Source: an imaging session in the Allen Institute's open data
# Cells that answer a picture after it has gone: deep visual cortex in a mouse that quit halfway

A picture appears for a quarter of a second and gives way to grey. In this patch of deep primary visual cortex, most of the cells that prefer the picture fire at once and then stop. Nearly a quarter of the strongly tuned cells do something else: they wait until the picture has gone and fire into the grey, each after its own favourite. Two largely different sets of neurons take turns representing the same scene, although some cells swap roles from one picture to another.

The session also holds an unplanned experiment. The mouse caught almost every change of picture for 33 minutes, then gave up while continuing to run. The cortex went on identifying pictures and flagging changes much as before. Its cells' responses weakened when the animal stood still, but not when it merely stopped working.

## The circuit and the task

Primary visual cortex receives the eye's signals through the thalamus, mainly in layer 4. Below that, layer 5 combines local and long-range input and sends output to other cortical areas, the midbrain and the striatum. This recording lies 375 micrometres deep, near the border of the two layers, in a 16-week-old male mouse.

Its excitatory neurons made GCaMP6s, a protein that brightens when a cell fires and fades over a second or two. Two-photon imaging followed 251 cells at 31 frames per second. It also recorded the neuropil, the mesh of axons and dendrites between the cell bodies, which pools the activity of many neurons near and far. The neuropil's glow has been subtracted from each cell, and response sizes are percentages of resting fluorescence.

The mouse was held by the head, free to run on a disc, and watched one of eight natural pictures flash for 250 milliseconds, again and again, with 500 milliseconds of grey between flashes. Licking when the picture changed earned water, and licking too early restarted the trial. It knew these pictures from 17 earlier sessions. The hour contained 266 changes, the first five rewarded for free, and 183 occasions on which a flash was left out. Five minutes of grey came before and after, and ten showings of a 30-second film closed the session.

Most cells, 230 of 251, distinguished the pictures at least faintly. In 105 the best picture drove a response above 5%, and these are the strongly tuned cells described below. Their second-best picture typically drew less than half as much. Together, the cells identified the picture on 95% of single flashes, judged by a readout trained on other trials.

Strongly tuned cells made up 58% of the cells on one side of the field and 20% on the other, where cell bodies were slightly smaller. The plane may cut obliquely from layer 5 into layer 4, or one side may simply have been imaged better. No cell can be assigned a layer with confidence.

## Flash cells and gap cells take turns

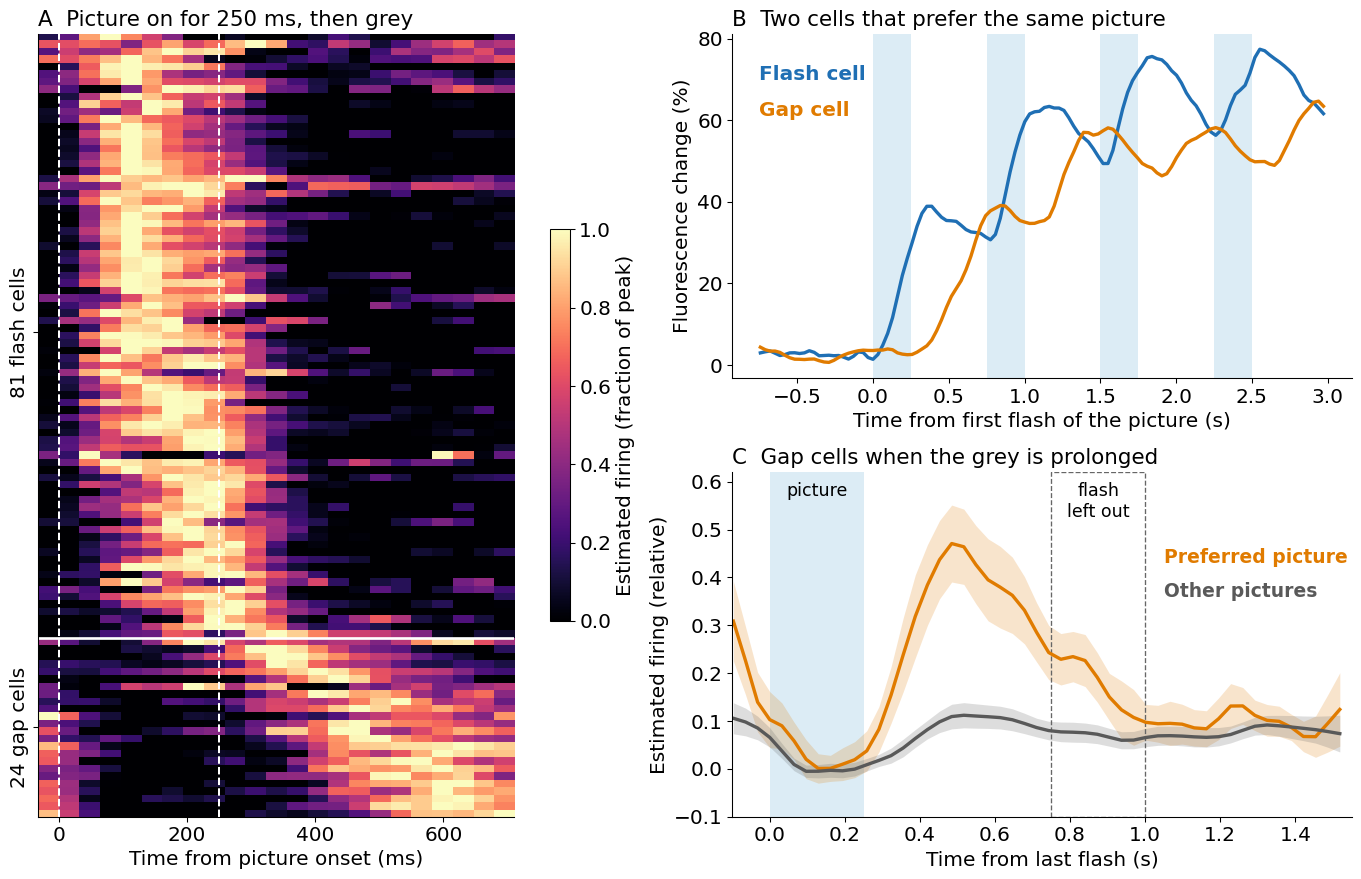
Eighty-one strongly tuned cells fired mainly during their favourite picture; call them flash cells. Their fluorescence was halfway to its peak at a median of 169 milliseconds after onset, with most between 130 and 235. The other 24, the gap cells, got halfway at 527 milliseconds, with most between 360 and 600. Panel A shows one cell per row, ordered on half the trials and displayed on the other half. Panel B shows one cell of each kind climbing in alternate steps to the same picture, whose flashes are shaded.

Each cell kept its timing for its favourite picture. The order among flash cells repeated across independent sets of trials (rank correlation 0.77) and between the early and late parts of the hour (0.60). Twenty-two of the 24 gap cells qualified as such in both sets of trials.

A slow indicator can make any response linger, but it cannot make a cell grow brighter long after firing has ended. Twenty gap cells brightened significantly during the grey after their favourite picture, and no flash cell did. Thirteen did so even with no neuropil subtracted. Gap responses also persisted during steady running without licks, so braking and drinking do not explain them.

Gap cells were about as selective as flash cells, responding roughly four times more after their favourite picture than after the others. Their brightening alone identified the vanished picture on 33% of trials, where chance is 12.5%.

The two groups need not be two cell types, because timing also depended on the picture. About a third of the gap cells brightened while some other picture was on the screen, and a few flash cells brightened in the grey after a picture that was not their favourite.

Responses that outlast a stimulus and carry its identity are known from the visual cortex of anaesthetised cats (Nikolić et al., 2009, PLoS Biology). Here they come largely from cells other than those that answered the picture itself. A likely mechanism is the reversal of contrast at offset: when a dark region returns to grey it brightens, which can excite a cell that the picture itself held down. That would also let one cell answer the arrival of one picture and the departure of another. Rebound from inhibition could add to this. Gap cells fired little during their favourite picture, and on the long grey screen after the task they were about twice as active as flash cells.

## The echo fades when a flash is left out

The task requires the mouse to remember a picture across the grey, and gap cells look like candidates for that memory. Omitted flashes test how long they hold on (panel C above). Their picture-specific activity began to fall before the next flash was due. About a second after the picture vanished, between 4% and 33% of it remained, depending on how firing is estimated from fluorescence. The group gave no second burst at the time when the missing flash would have ended. Gap cells thus supply an echo long enough to span the usual interval, with no sign that they track the rhythm. Whether the mouse uses it is unknown.

A mostly different set of 19 cells, only three of them gap cells, brightened during omissions. These might be taken for detectors of a broken expectation. But they were also among the cells most active on the long grey screen, with a median of 3.3 large calcium transients per minute against 0.4 in the rest. Their activity built up through the blank and collapsed when a picture returned. The simplest reading is that pictures suppress them and a longer pause releases them. They were somewhat more active during omissions than on steady grey, so some rebound or anticipation may contribute. Similar ramps are known in VIP interneurons, a class of inhibitory cell, in this task (Garrett et al., 2020, eLife).

## One picture drew the gap cells and troubled the mouse

Flash cells spread their preferences evenly, with 7 to 13 cells per picture. Gap cells did not: nine of the 24, including the two strongest, preferred the same picture. An even spread would produce such a pile-up on any picture about once in 75 tries.

That picture was also the mouse's weak point. While working, it caught 7 of 12 changes to it, against 112 of 115 changes to the other seven. Repeats of it provoked the fewest mistaken licks, 2% against 6 to 14%.

One guess is that this picture pushes an unusual share of the cortical response into the grey, too late for a mouse that typically licks at 410 milliseconds. The evidence is thin. Flash responses still identified the picture on 97% of changes to it. Its neuropil response to a change was among the weakest, but another picture with an equally weak one was caught 16 times out of 16. The link rests on one picture and one small patch of cortex.

## A change doubles the neuropil response but adds less to the best-tuned cells

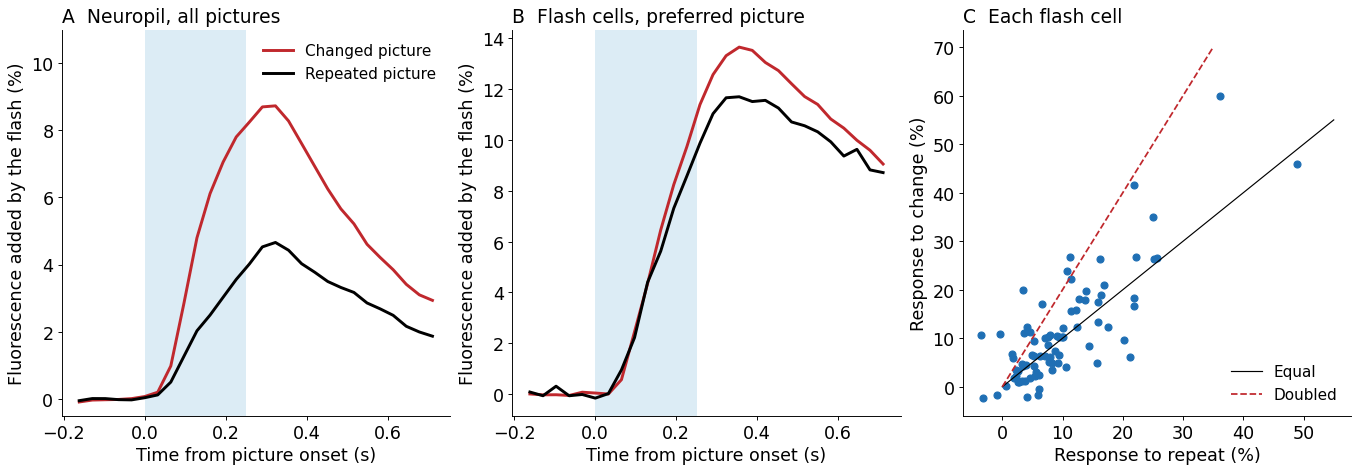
Compared with an omitted flash, and averaged around the peak, a repeated picture added 3.9% to the neuropil's fluorescence and a changed picture added 7.7% (panel A). The two responses separated by about 65 milliseconds, essentially as soon as they began. The mouse had not halved its running speed until about 230 milliseconds, so its reaction cannot have started the difference.

The flash cells behaved differently (panel B). Their favourite picture added 10.0% as a repeat and 11.5% as a change, a ratio of 1.15 (95% interval for these cells, 1.06 to 1.23). A lighter neuropil subtraction gave 1.20. They also barely tired: during running, their response after more than two dozen repeats was at least nine-tenths of that after four to seven.

The average hides real differences between cells (panel C). Some favoured changes and others repeats, and each cell's leaning reproduced across separate trials (rank correlation 0.65). Flash cells were identified mostly from repeats, which favours cells that adapt little. Cells picked on changes and repeats equally, then tested on other trials, gave a ratio of about 1.3, and those picked on changes alone about 1.6. Averaged over all cell bodies and pictures the ratio was 1.3 to 1.7, depending on the neuropil subtraction.

The tissue therefore carries a fairly steady report of which picture is present alongside a more diffuse report that it has changed. The diffuse part could come from many weakly driven local cells, from dendrites of deeper cells, or from incoming axons, and any share of it in the cell bodies would be partly lost in the subtraction. Neuropil is known to respond more reliably than neighbouring cell bodies (Lee et al., 2017, Frontiers in Neural Circuits), but its sources cannot be separated here.

A difference that appears so early suggests adaptation: inputs used by the repeated picture would be weakened, and a different picture would arrive through rested ones. A model built on such depressing synapses reproduces the errors mice make in this task, including licks at the flash after an omission (Hu et al., 2021, PLoS Computational Biology). This mouse fits. While working, it licked at 3% of omissions and 9% of ordinary repeats, but at 59% of the repeats that followed an omission. The neuropil response to those flashes lay between that to a repeat and that to a change, as partial recovery predicts. It was the same size whether or not the mouse licked, so it did not settle the choice by itself.

## Quitting left the signals intact, while stopping weakened the picture code

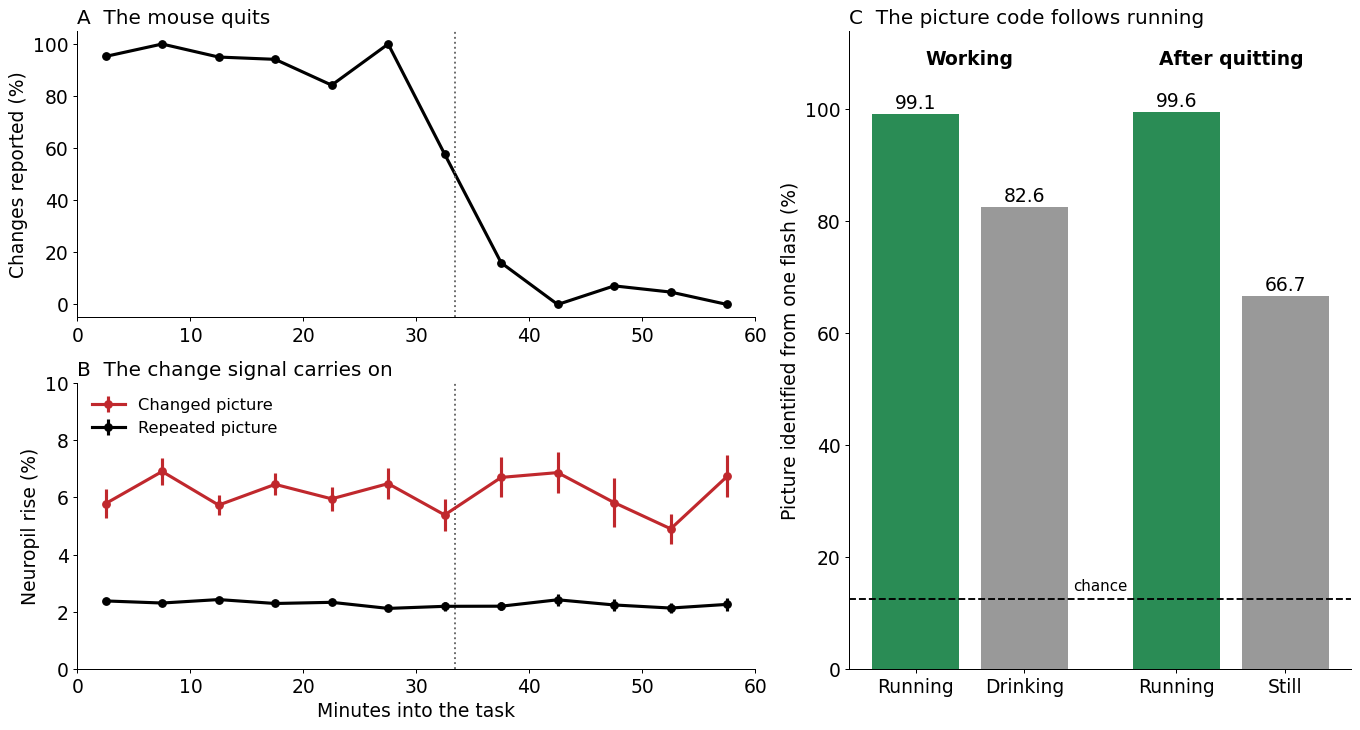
The mouse reported 119 of 127 changes in the first 33 minutes, though it also cut short more than half of its trials by licking early. Afterwards it reported 9 of 134 (panel A). It may have drunk enough. It did not seem drowsy: it still ran 73% of the time, down from 82% and more slowly, and its pupil was 16% wider.

The change signal carried on (panel B). Measured from the level just before the flash, the neuropil rose 6.2% on changes that the working mouse answered and 6.3% on changes it later ignored. During running, the cells identified the picture on 99.1% of repeats before quitting and 99.6% afterwards (panel C). Scores so near the ceiling could hide a loss, but the flash cells' responses during running did not shrink either. The failure to lick probably arose downstream, where visual evidence is turned into action.

Two results qualify this. Single neuropil responses grew more variable late in the hour, partly because the mouse kept starting and stopping, so that a change outranked a repeat in 90% of comparisons, down from 98%. And the eight changes missed during the working period gave a rise of only 3.8%, though five of them involved the difficult picture. Occasional lapses may have a sensory cause that wholesale quitting does not.

Standing still had a much larger effect. Within the period after quitting, the picture-specific response of flash cells fell from 11.9% during running to 4.7% at rest, and it fell in 73 of the 81 cells. Gap cells dropped from 10.5% to 2.6%. Picture identification fell to 67%, and a readout trained only on rest did no better. Among flashes matched for picture, gaze, pupil size and time in the session, it was still at least 99% during running against roughly two-thirds at rest.

The working mouse stopped to drink after each success, and its cortex showed a similar dip. On the two flashes after a reward, its flash cells gave 5.5% instead of 9.6%, and identification fell to 83%. This looks like adaptation to the new picture, but it vanished when the mouse later ran through changes without stopping. Stopping is the likely cause, though licking and reward came with it.

Running is known to make visual responses more reliable and easier to read out (Christensen and Pillow, 2022, Nature Communications). Neuromodulators, local inhibitory circuits and stronger thalamic drive are all candidate causes, and this recording cannot choose among them.

## Preferences held better than response sizes

Between the first and last 20 minutes of the task, a typical strongly tuned cell kept the shape of its tuning across the eight pictures, with a correlation of 0.87. Trial-to-trial variability alone would have given 0.94. The single best picture stayed the same in 63% of cells, against an expected 75%. Preferences therefore shifted, but modestly.

Response sizes moved much more. In 48 of the 105 cells, the response to the favourite picture doubled or halved, with 32 rising and 16 falling; about 11 such cells were expected by chance. The population message survived. A readout trained only while the mouse was working identified 91% of pictures after it quit, nearly matching the 93% of one trained on that later period.

These changes should not be taken as learning. The tissue slid about 45 micrometres sideways during the session. That movement was corrected, but any accompanying movement in depth could not be. Cells whose resting brightness rose relative to their surroundings tended to gain response, as expected if they were drifting into focus, but the link was weak (rank correlation about 0.2). The widening pupil may also have contributed. How much of the change belongs to the neurons themselves is unknown.

## Cells that look like twins until the scene changes

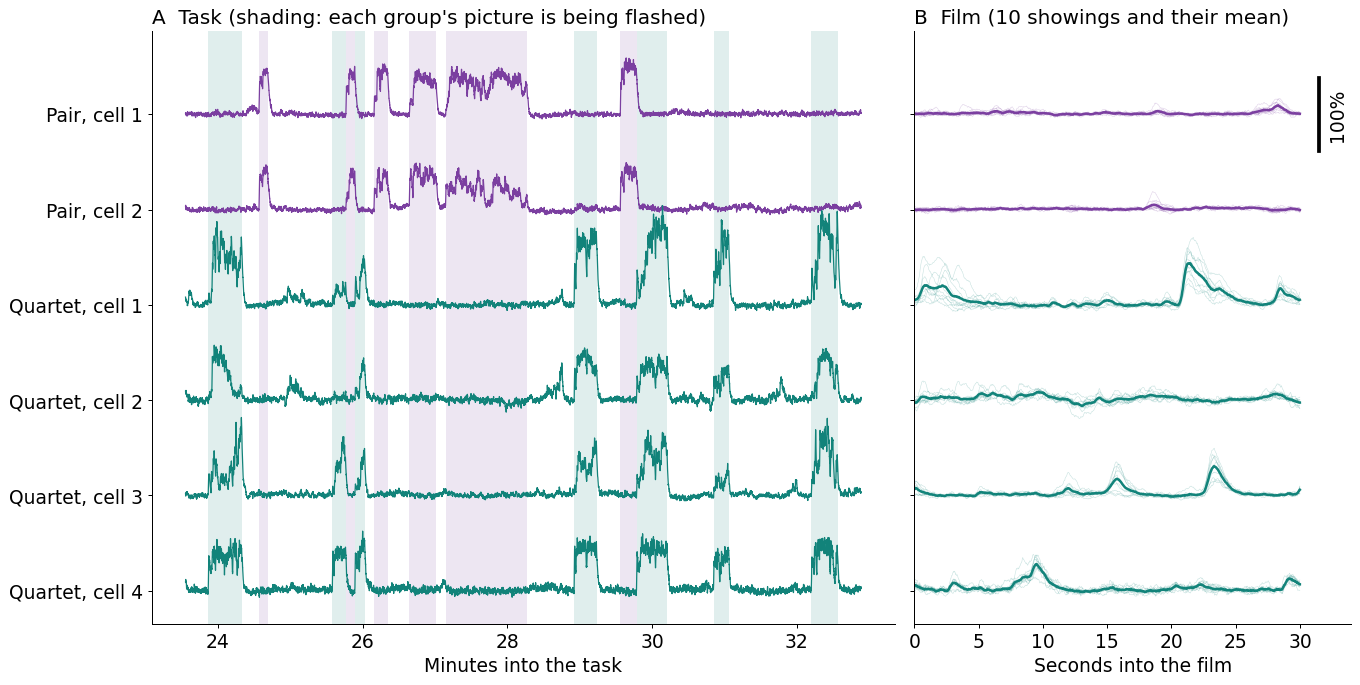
The most striking cells were a pair 111 micrometres apart. Both answered flash after flash of one picture, so that the slow indicator stayed bright until the picture was replaced, even through a stretch of about a minute (panel A). Each stood above its background range on at least 98% of that picture's 747 flashes, and their traces correlated at 0.88. The film drew almost nothing from either (panel B).

A quartet spread over 110 to 240 micrometres was devoted to another picture, with correlations of 0.60 to 0.74 during the task. It looked like a tightly wired assembly. In the film its members responded at different moments, and their correlations fell to between about −0.2 and 0.2. The same held generally: flash cells that shared a favourite picture had film responses correlated at only 0.03, hardly more than other pairs. A natural picture contains many features, and these cells probably respond to different ones that happen to occur together in it.

The film also changed which cells were active. Of the 146 cells that the eight pictures drove weakly or not at all, 112 followed the film reliably, and the group's rate of large transients rose from 0.6 per minute at the end of the task to 1.4. Faster running and a wider pupil may account for some of that rise, but not for responses tied to particular scenes.

Gap cells did not need a grey screen to fire. One of the strongest fell almost silent during the film, but about half were at least as active as late in the task, and their peak responses to the film typically matched those of flash cells, at about 25%. This fits the idea that they answer local changes in contrast, which a moving scene also supplies.

All of this comes from one plane in one mouse, and the mechanisms are inferences. The most direct next test would be to show each picture's photographic negative. If gap cells respond to reversed contrast, they should fire during the negative of their favourite picture, and so become flash cells.

